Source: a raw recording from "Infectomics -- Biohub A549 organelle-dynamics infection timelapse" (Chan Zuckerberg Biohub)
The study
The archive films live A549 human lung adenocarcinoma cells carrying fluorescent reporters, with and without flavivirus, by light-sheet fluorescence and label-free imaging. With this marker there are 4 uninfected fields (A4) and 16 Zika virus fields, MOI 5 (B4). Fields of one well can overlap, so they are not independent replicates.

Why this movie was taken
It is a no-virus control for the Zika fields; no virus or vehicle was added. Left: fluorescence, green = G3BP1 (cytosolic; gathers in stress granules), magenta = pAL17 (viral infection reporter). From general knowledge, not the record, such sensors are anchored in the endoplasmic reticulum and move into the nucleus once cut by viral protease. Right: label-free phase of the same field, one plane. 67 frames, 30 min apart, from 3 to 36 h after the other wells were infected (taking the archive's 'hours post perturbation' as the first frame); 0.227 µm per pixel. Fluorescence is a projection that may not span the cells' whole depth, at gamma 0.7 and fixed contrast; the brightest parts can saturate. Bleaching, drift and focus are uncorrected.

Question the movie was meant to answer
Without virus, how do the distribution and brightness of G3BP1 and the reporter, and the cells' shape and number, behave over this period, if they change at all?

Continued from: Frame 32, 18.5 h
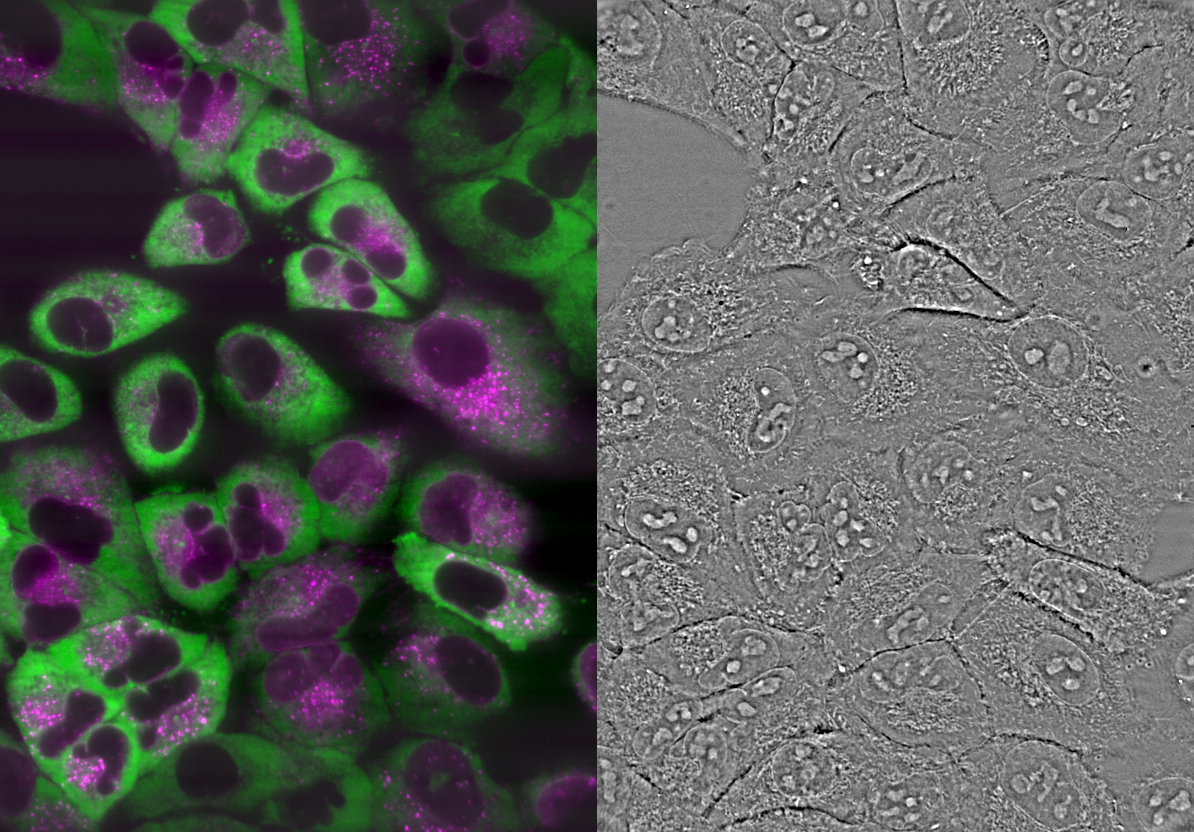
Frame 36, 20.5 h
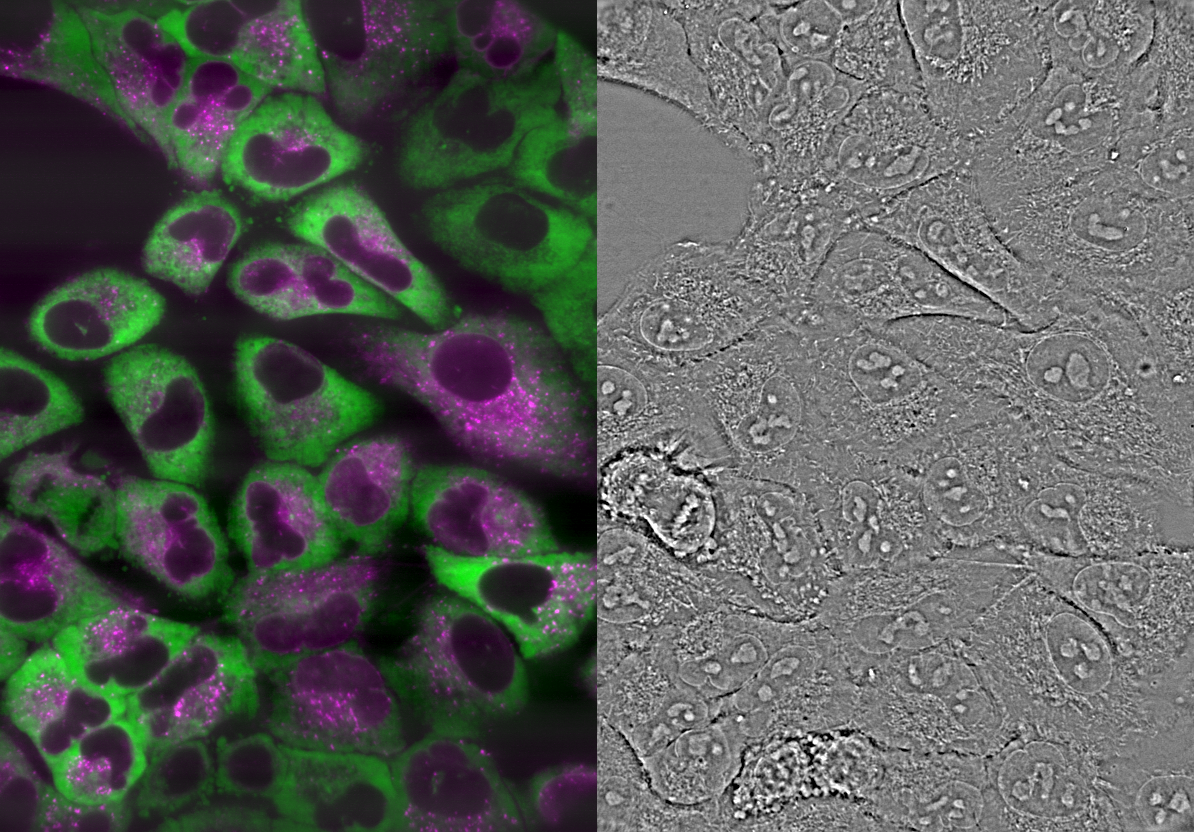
Cell division has resumed after the pause, still without clear stress granules. The dim cell at the lower edge was interphase at 18.5 h, rounded by 19.5 h, and had become two blebbing daughters by 20.0 h. They are now flattening around small, G3BP1-free nuclei. At the left, another cell kept its nuclear void until 19.5 h; by 20.0 h G3BP1 was seeping into it as the envelope broke down. Now the cell has contracted on retraction fibres into a waisted shape, with two G3BP1-excluding chromosome bands about 12 µm apart and G3BP1 filling the space between them: late anaphase, with the furrow starting to close. Breakdown, congression and separation therefore took about an hour here.

The broad cell's presumed daughters have moved apart, and one shed G3BP1-filled beads as its margin withdrew, supporting membrane remnants rather than granules. The three-lobed nucleus has stayed divided for two hours, making separate or micronuclei more plausible, though hidden bridges remain possible; its sister's two lobes now form one elongated nucleus. The reporter-rich cell's puncta spread outward without clear nuclear accumulation.

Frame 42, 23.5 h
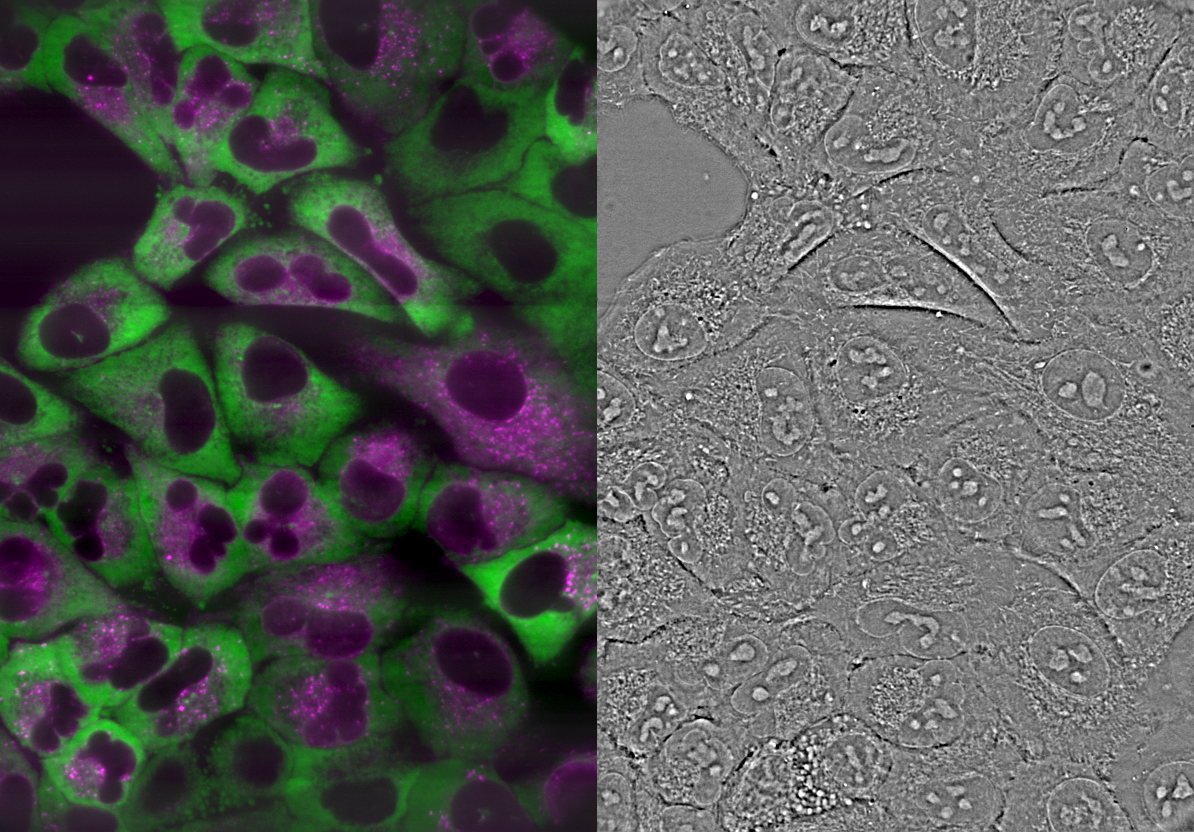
Several interphase nuclei are becoming more deeply lobed, without mitotic rounding. Among the earlier daughters in the lower centre, two indented nuclei divide into rounded lobes around reporter-rich membranes over three hours; the two dim cells below follow. Pulling or pressing by centrosome-anchored microtubules on soft nuclei is probable, but mitotic errors or imaging stress could contribute. In the three-lobed nucleus, the two smaller lobes repeatedly join into a C shape, so my argument for separate or micronuclei now looks weaker.

The anaphase cell at the left had become two cells by 21.0 h, and their nuclei were lobed or deeply notched from the first frame in which they were visible, so here lobing arose as the envelopes re-formed. At the upper edge, another cell showed condensed chromosomes at 21.0 h, a small cell with a compact dark band at 21.5 h, and a flat cell with a full nucleus at 22.0 h, so it divided. One lower-edge daughter stays packed with refractile vesicles or blebs, slower to recover than the others; its fate is open.

Neighbours broaden into remaining gaps, and the reporter-rich cell's puncta spread through its cytoplasm without clear nuclear accumulation. G3BP1 still forms no clear stress granules.

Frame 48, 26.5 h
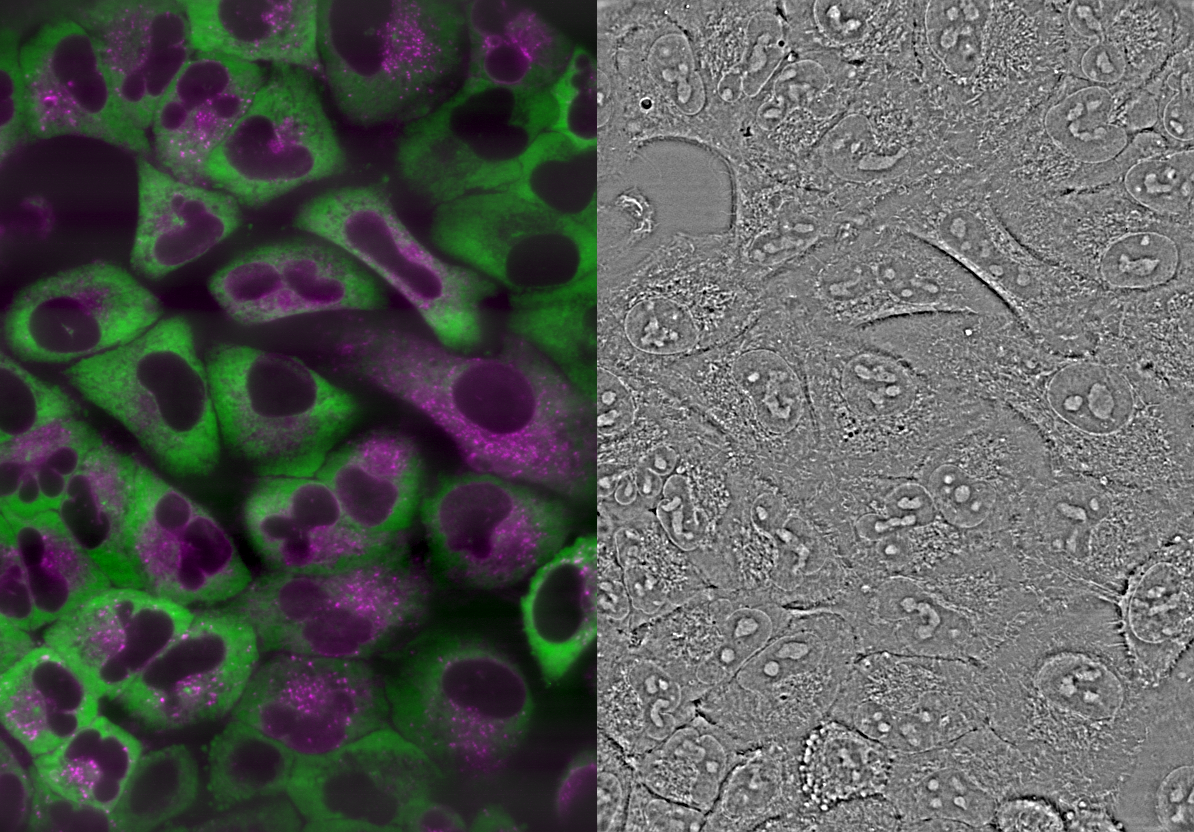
Proliferation continues, and a new division shows that nuclear lobing can begin soon after mitosis. The left-edge cell, whose reporter-hazed nucleus still excluded G3BP1 at 23.5 h, rounded by 24.0 h and was two small daughters by 24.5 h. By 25.5 h they had flattened around cleft nuclei beside reporter patches, with clefts still present now. This supports envelopes re-forming or expanding around centrosome-associated membranes, though missegregation remains possible. Along the lower edge, another cell rounded by 25.0 h with its reporter in a few large clusters, stayed round at 25.5 h, lengthened at 26.0 h and is now two adjoining bodies, so it has divided.

The bright right-edge cell has contracted onto retraction fibres since 26.0 h, but its nucleus still excludes G3BP1, so this is early mitotic rounding or simple retraction. The vesicle-packed daughter keeps an intact nucleus ringed by refractile beads, arguing against rapid death. The upper-left gap narrows as margins advance; the faint reporter-bearing ruffle now inside it probably belongs to an entering cell. G3BP1 remains without clear stress granules.

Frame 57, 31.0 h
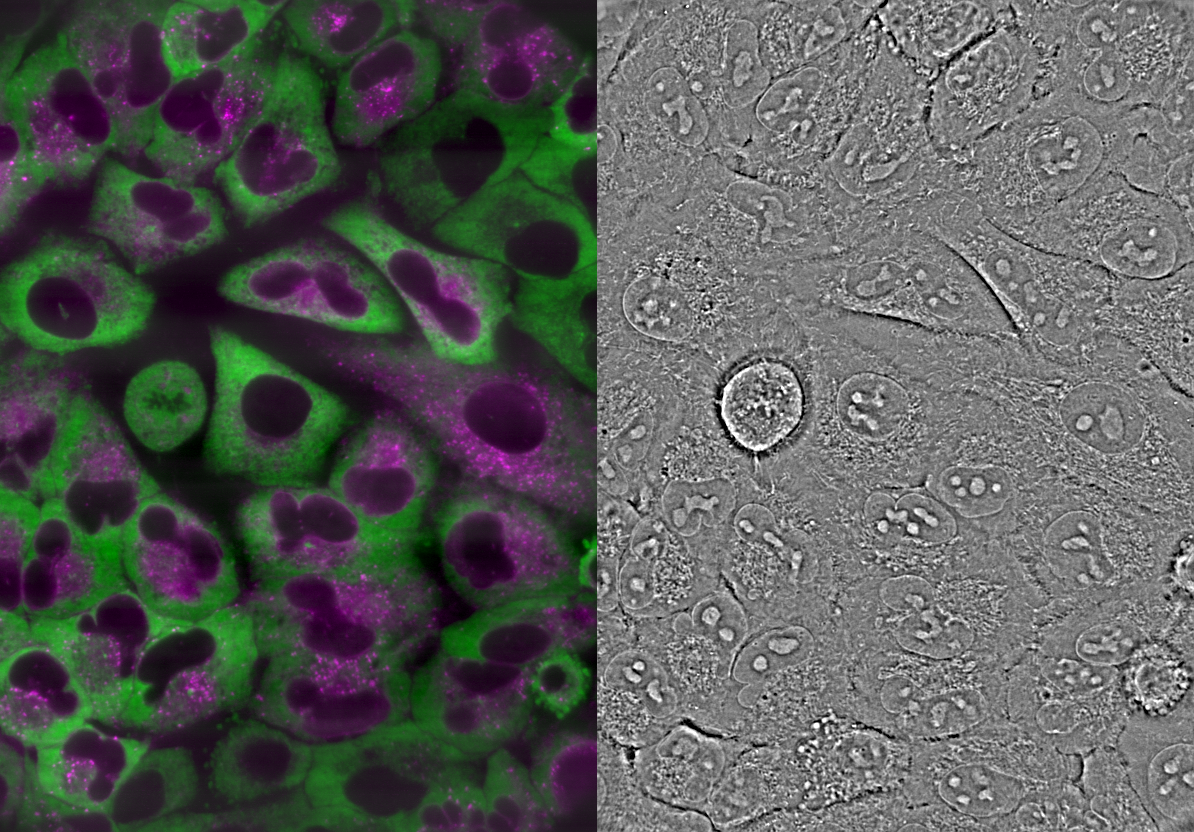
The monolayer keeps dividing and closes its remaining gaps, with no clear stress granules. The right-edge cell was indeed in early mitotic rounding: its nucleus held until 28.5 h, it rounded by 29.0 h, and by 30.0 h two blebbing cells stood there. One is still rounded around a compact G3BP1-free nucleus, so it is respreading slowly. The lower-right cell was faster: rounded at 28.0 h, in telophase at 28.5 h and two daughters at 29.0 h, when one nucleus was already split into lobes around its reporter. A cell at the upper edge rounded at 28.5 h and at 29.0 h was two cells still joined by a bridge. Another nearby rounded at 30.0 h and is also now two cells, with reporter puncta beside or over their nuclei.

The left of the two triangular G3BP1 cells contracted around a notched but intact nucleus at 30.0 h. It is now a sphere whose central G3BP1-excluding band is probably chromosomes at or nearing metaphase.

A thin G3BP1-filled streak inside the oval left cell's nucleus has lasted the whole interval; reporter marks it too, so it is probably a stable invagination of its envelope. Neighbours have closed the upper-left gap, though the first reporter-bearing ruffle there withdrew before closure.

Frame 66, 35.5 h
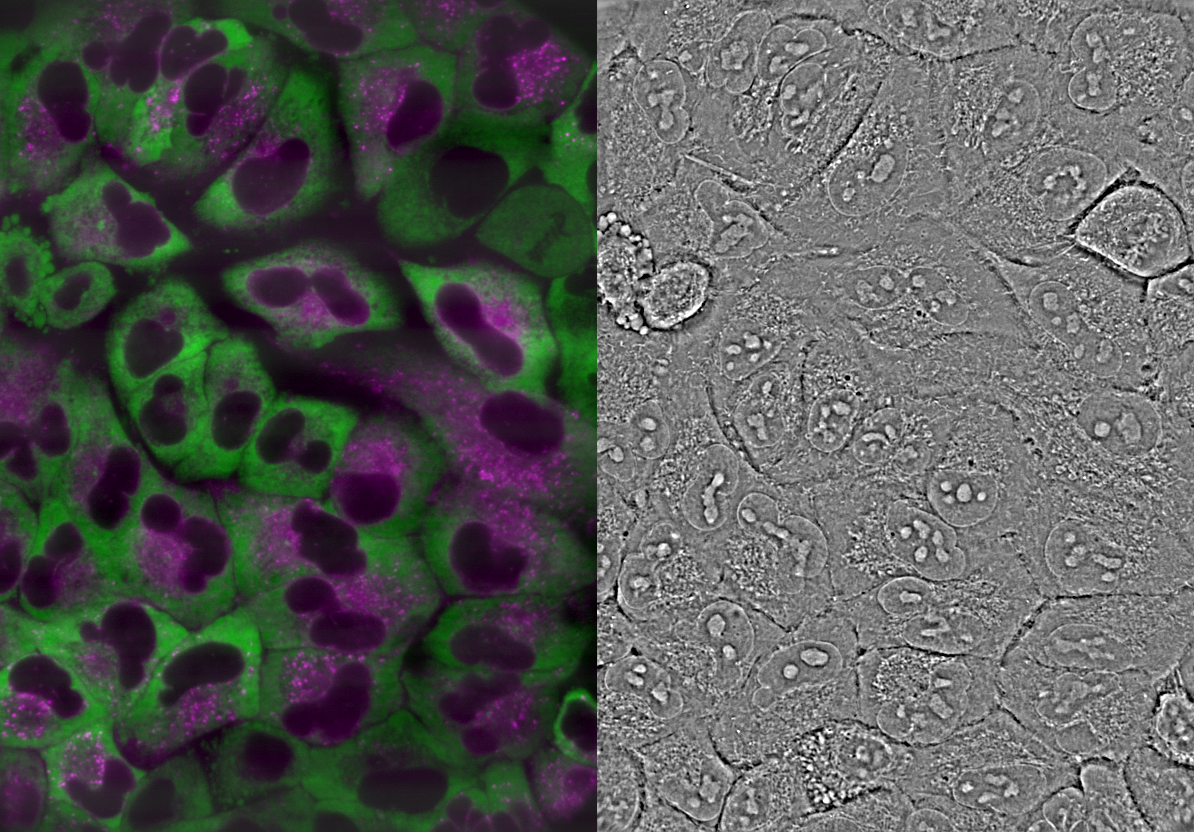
These uninfected cells are still cycling at 35.5 h, with G3BP1 diffuse and no clear stress granules even as the layer becomes crowded. The left triangular cell had become two blebbing cells by 31.5 h. Its right neighbour still had a smooth, round nucleus at 32.0 h, but by 32.5 h had rounded around condensing or congressing chromosomes; it showed a plate at 33.0 h and was two cells by 33.5 h. The four daughters now form a compact cluster, flattened against one another.

Several of their nuclei became notched or lobed within one to two hours. Since the right mother's nucleus was smooth, lobing here arose at or after mitosis rather than being inherited. Faint reporter haze over one first-pair nucleus fell only slightly as it flattened and stayed near three quarters of the surrounding cytoplasm, so it did not build up as cleavage would make it do.

The left oval cell kept its nuclear streak until 34.0 h, then rounded by 34.5 h, showed a metaphase plate at 35.0 h and is now two blebbing cells, so the probable invagination did not block division. A dim upper-right cell is contracted around an irregular G3BP1-excluding band, probably another mitosis.

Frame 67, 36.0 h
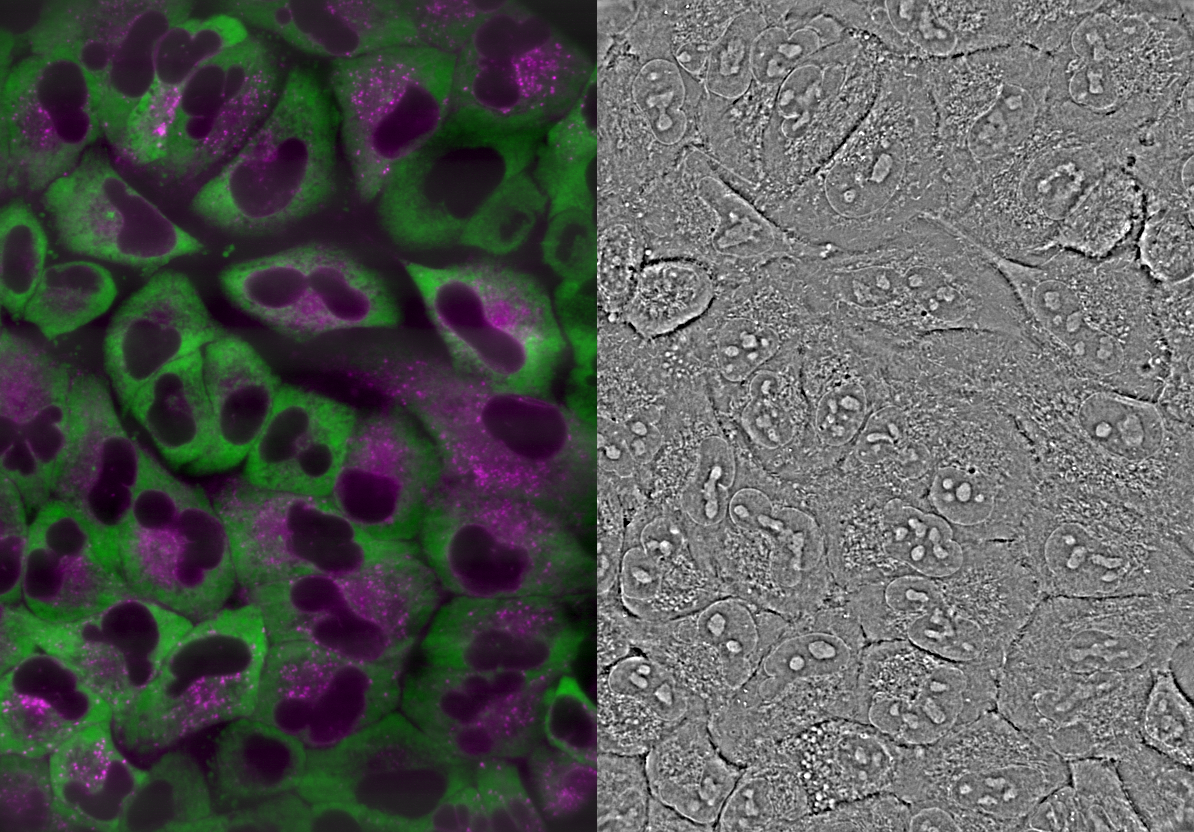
The last two divisions resolve normally, so these uninfected cells are still proliferating when the movie ends. The left pair has left its blebbing state within 30 min: the upper daughter's blebs are gone, and its G3BP1-free nucleus has enlarged into a smooth oval, while the lower one broadens more slowly. This fits cortical contractility relaxing as adhesion and nuclear import resume. Reporter haze over both nuclei, stronger in the lower, is probably the transient post-mitotic kind.

The upper-right cell was indeed mitotic. It is now two daughters, each with a small, irregular or curved G3BP1-free nucleus, so it was probably already at metaphase or later at 35.5 h. The four-cell cluster keeps its notched nuclei, and the vesicle-packed lower-edge daughter remains intact.

Without virus, then, the layer crowds through repeated division, many nuclei become lobed, G3BP1 stays diffuse, and the reporter stays mainly perinuclear or punctate. Weak nuclear haze and lobing alone should not be read as infection in the Zika fields.

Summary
These uninfected A549 cells stay in an active growth cycle and fill the field. G3BP1 remains soluble and cytosolic throughout, with no clear stress granules through migration, blebbing, division or crowding. About 25 divisions occur, from 4.5 to 36 h, clustered at 12-14 and 16.5-17.5 h. A cell rounds onto retraction fibres, and G3BP1 enters the former nuclear region but not the chromosomes. Two daughters usually appear within 30-60 min, then rebuild envelopes that exclude G3BP1 and carry a reporter rim. Reporter puncta gather beside the new nuclei, probably on endosomal or Golgi membranes near centrosomes.

Early cells migrate through transient protrusions and ruffles, some with vacuoles suggesting macropinocytosis. One narrow cell alternated blebbing and spreading from 7.5 to 12 h around an intact nucleus, so blebbing alone did not mean death. Smooth, cell-free area falls from about a quarter of the field at 3 h to about 5% by 13.5 h and almost none by 30 h. Some nuclei are deeply lobed from the start and more become so, often beside reporter-rich membranes: about half are clearly non-convex at 3 h and about three quarters after 21 h, as in a second control field. Final daughters are still respreading at 36 h.

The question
Mostly answered. Distribution, shape and number are clear: G3BP1 stays diffuse, and the reporter stays mainly perinuclear or punctate. Over nuclei it stays near 0.7 of the level in the surrounding cytoplasm from 3 to 36 h. Cells go from spread and motile (3.0 h) to tightly packed (36.0 h), and visible nuclei rise from roughly 25 to just under 50, approximate because cells cross the edges. Mitosis alters both markers briefly (7.5, 13.5, 16.5 and 35.5 h). The sensor works in this experiment: in one Zika field, nuclear reporter passes the cytoplasm in many cells from about 18 h and G3BP1 puncta become plain later. In A549 cells such puncta can be RNase L-dependent bodies rather than stress granules (PMC10830107).

Both markers dim. In the oval cell, which does not divide between 4.5 and 34 h, bright cytoplasmic G3BP1 falls by more than half from 8 to 34 h; in the reporter-rich cell, which never divides, the brightest reporter falls by about two thirds. Dilution by division cannot explain these two cases, but bleaching, spreading, focus and lower synthesis cannot be separated. Fields of one well cannot show the variation between wells.

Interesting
1. Nuclei lobe around reporter-rich membranes, sometimes by the first frame after division (15.0, 21.0, 29.0 h). Microtubules or membranes may shape soft nuclei; missegregation or light stress could contribute, since oxidant exposure during mitosis deforms nuclei in other cell lines (PMC6548778). The lobing is certain, its cause is not, and it was present at 3 h. Image lamin, chromatin and centrosomes in depth, perturb microtubules or dynein, and compare reduced light and reporter-free cells.

2. Daughter nuclei can show reporter haze that fades in some but persists in others (15.5, 18.5, 36.0 h). G3BP1 over the same nuclei rises and falls with it in the measured cases, so out-of-focus and envelope light probably contribute; trapped soluble sensor is not excluded. It is far weaker than in clearly positive Zika nuclei, but could mimic weak cleavage. Moderate confidence. Use confocal sections, a protease-resistant sensor and blots.

3. The second division's daughters (8.0 h) appear to be the triangular cells that were two by 31.5 and 33.5 h, giving cycles of about 23.5 and 25.5 h, close to the 23.6 h doubling reported for A549 (PMC7781920). The oval cell, from the first division, took about 31 h. Its nuclear streak began as the cleft between post-mitotic lobes (5.0-6.0 h), lay inside the nucleus by 7.0 h and lasted to 34 h. Good confidence in lineage, low in any link between streak and delay. Track every frame with a cell-cycle reporter and lamin marker across many lineages.

